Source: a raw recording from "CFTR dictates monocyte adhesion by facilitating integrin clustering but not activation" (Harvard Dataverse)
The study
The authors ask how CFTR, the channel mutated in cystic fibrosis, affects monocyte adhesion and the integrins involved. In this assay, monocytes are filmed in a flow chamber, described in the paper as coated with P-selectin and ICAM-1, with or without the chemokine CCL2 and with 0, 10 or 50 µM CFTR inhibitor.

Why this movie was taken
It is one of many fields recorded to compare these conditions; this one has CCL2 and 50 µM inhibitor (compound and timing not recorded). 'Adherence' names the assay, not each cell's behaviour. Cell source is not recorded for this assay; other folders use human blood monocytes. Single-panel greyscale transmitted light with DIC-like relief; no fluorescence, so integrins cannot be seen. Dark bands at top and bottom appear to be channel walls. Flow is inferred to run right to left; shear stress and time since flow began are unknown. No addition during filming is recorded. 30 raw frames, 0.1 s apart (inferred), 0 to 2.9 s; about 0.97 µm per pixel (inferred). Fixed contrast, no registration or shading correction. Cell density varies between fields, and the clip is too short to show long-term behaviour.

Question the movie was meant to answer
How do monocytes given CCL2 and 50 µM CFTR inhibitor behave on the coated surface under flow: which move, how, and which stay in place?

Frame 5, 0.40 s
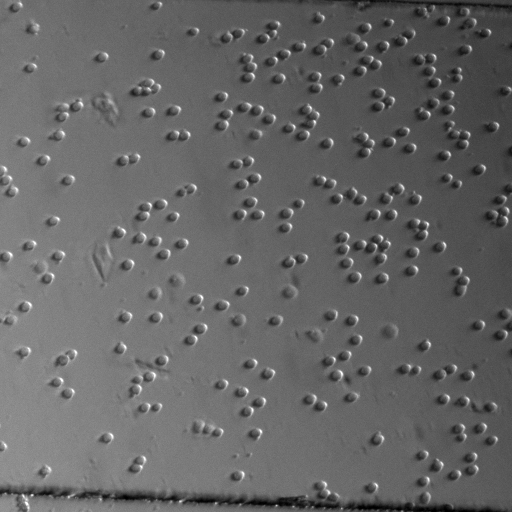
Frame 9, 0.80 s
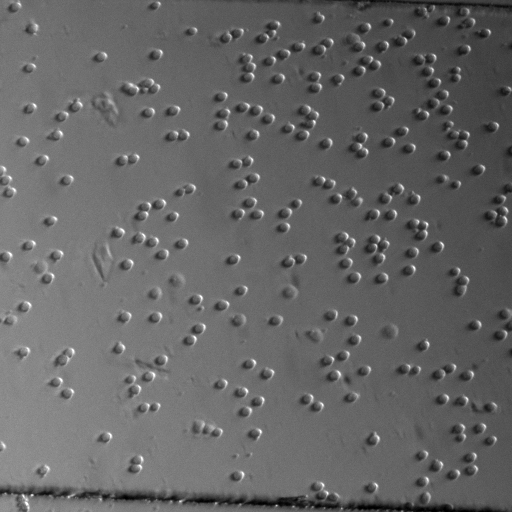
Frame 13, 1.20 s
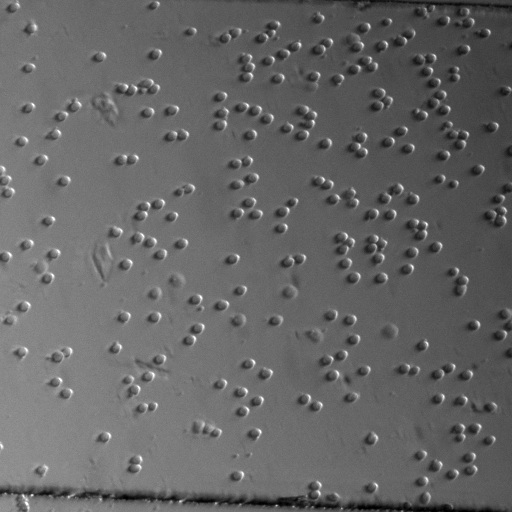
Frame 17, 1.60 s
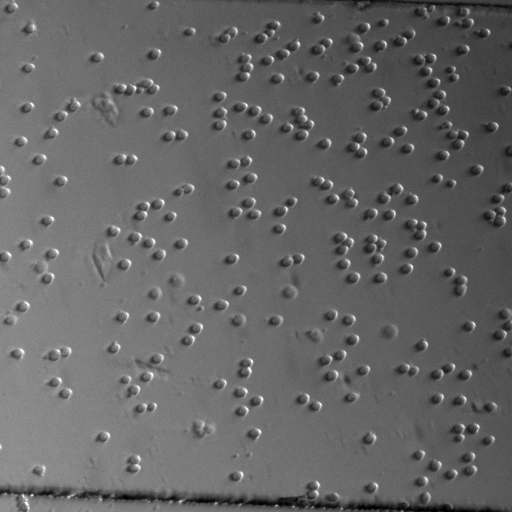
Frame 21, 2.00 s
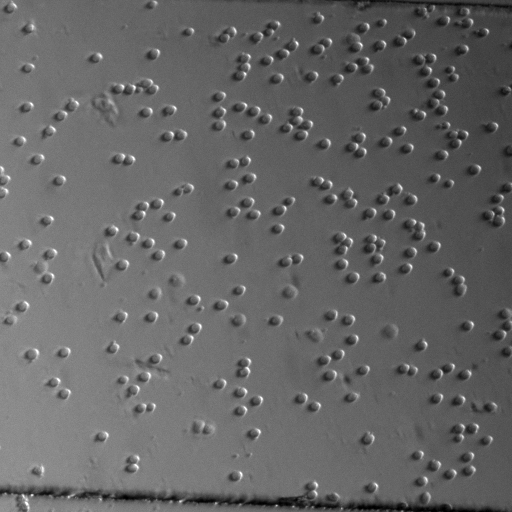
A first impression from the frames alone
Abrupt slips and releases come mostly from cells already touching a neighbour. Frames: most sudden events start in a touching group: a pair (0.1-0.3 s), a mid-channel trio member (0.1 s), cluster members (0.5-0.6 and 1.4-1.5 s), pair members (1.2 and 1.7 s), the leader of a four-cell row (2.1 s), trio members (2.3-2.7 s), and a chain and pairs (2.8-2.9 s). Few start in open space (about 0.3 s, 1.8-1.9 s, and one near the lower wall at 2.9 s). Many cells are isolated, so this may be a real excess, but I have not calculated the rate per cell. The notes treat neighbours mainly as brakes. Inference: contact may also destabilise cells, through collisions between cells creeping at different speeds, disturbed local flow, or lifting of a cell off the coating by its partner.

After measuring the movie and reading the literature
Touching monocytes slip more in one field only
In one three-second film, monocytes touching a neighbour slipped or let go about twice as often as the others, but none of five sister films repeated this clearly, so contact is not shown to be a general trigger for release.

The claim needed four tests: slip rate per cell-second in and out of contact, equal detection, a permutation within density and position, and repetition. All were run. Repetition came out against it. Blocking cell-cell adhesion molecules could not be tested.

In the main film most of the reader's events can be seen. I tracked every cell and kept only events confirmed by a change in the image, because the detector often loses crowded cells that have not moved. Artificial slips were recovered equally in touching and isolated cells.

Here the impression partly holds. Of 34 onsets, 16 began in contact, against 28% of cell-time: a ratio of 2.3 (95% CI 1.0-4.9), or 1.9 within strata (p about 0.05). Only 2 of 34 began at least 20 px from a neighbour, so the reader was right that few start in open space in this field.

The five other fields, three with the same treatment, do not repeat it: 19 of 98 onsets in contact, ratio 0.83 (CI 0.45-1.35), and 47 of 98 well away from any neighbour. This excludes a twofold effect there, not a modest one. Over six fields the stratified ratio is 1.09 (p=0.21). Main differs from the others (p=0.003), but it is the field that prompted the question, and its isolated cells are unusually stable. A local cause, such as arriving cells striking loose clusters, is possible and untested.

Some results point the other way. Cells that overlap (under 9 px) slipped more in both sets: ratio 2.45 on seven onsets (CI 0.84-4.58), significant only if linked slips are counted separately. Large events were raised before merging (p=0.034) but not after (p=0.126). The crowding artefact would also push in this direction. No projection or averaging is involved, but a three-second excerpt gives few events per field.

I therefore think slips mostly reflect each cell's own attachment failing (about 65%). On P-selectin a forward microjump follows the breaking of one tether (PMC4928115). Tethers and integrins are invisible here, so this is inference. Neighbours disturb flow around adherent cells (PMC3281875), but an effect on release is not shown; nor is braking (2.1 vs 2.5 um/s, p=0.07).

One side lead: five of 221 touching pairs had joint events, against 0.5 expected (p=0.002), one of them a pair leaving together. This is about four incidents in two of six films, chosen afterwards, and is what joined cells would do.

The record does not mention neighbours and the paper could not be opened. As a general claim the finding fails.

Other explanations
1) Contact destabilises cells in general (collision, disturbed flow, lifting). For: main RR 2.26; overlapping cells RR 2.45 merged on 7 onsets; large events stratified 1.47 unmerged, p=0.034. Against: no excess in five fields at <12.5 px; large events 1.24, p=0.126 when merged; no clear dependence on whether the neighbour is upstream, lateral or downstream. About 15%; a modest effect (RR up to 1.35 in the other fields) is not excluded.
2) A local cause in main: arriving cells striking groups, or loose clusters (x340-360 y200-245; x300 y115; x416 y230). For: repeated slips by some cluster members, arrivals joining groups. Against: few incidents, not tested. It does not by itself explain why main's isolated cells are so stable. About 40% as a contributor.
3) Detector artefact in crowded groups: explains many raw losses (0.027 vs 0.005/s), largely removed by the patch check; residual bias would favour touching cells because a moving neighbour changes their patch too.
4) Neighbours as brakes: creep 2.1 vs 2.5 um/s, p=0.07; not established.

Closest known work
Nearest opened: PMC3281875 (passages): flow around an adherent neutrophil and a tumour cell that collides, aggregates, adheres and detaches. Same: a neighbour changes local shear on an adherent cell. Differs: heterotypic pairs, flow profiles, no release rates by contact.
PMC4928115 (opened, passages): breaking one tether gives a forward microjump in neutrophils on P-selectin. Same: abrupt slip without need of a neighbour. Differs: mouse neutrophils, high shear, tethers seen.
PMC13685610 (opened, passages): actin cortex and integrin clustering; no neighbour analysis.
PMC8230032 (not opened; abstract): neutrophil tether mechanics.
Remembered, not found by search: multiparticle adhesive dynamics and hydrodynamic interaction of rolling cells; a lead only.
Left as new: only per-cell-second slip rates by contact in this assay, with a null pooled result; no new biology is claimed.

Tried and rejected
Raw track losses as releases: many show no motion. 14 px cut with all losses counted: excess inflated by dropouts. Contact cuts 11.5 and 14 px: merged all-field stratified RR 1.06 and 1.00. Neighbour direction: no clear dependence. Larger events: weak excess that fades after merging. Not run: L-selectin or PSGL-1 blocking (no such data); longer films; treatment comparison (four inhibitor-plus-CCL2 fields, one vehicle, one inhibitor-only). The density-and-position-preserving permutation was run within strata, not with exact positions fixed.

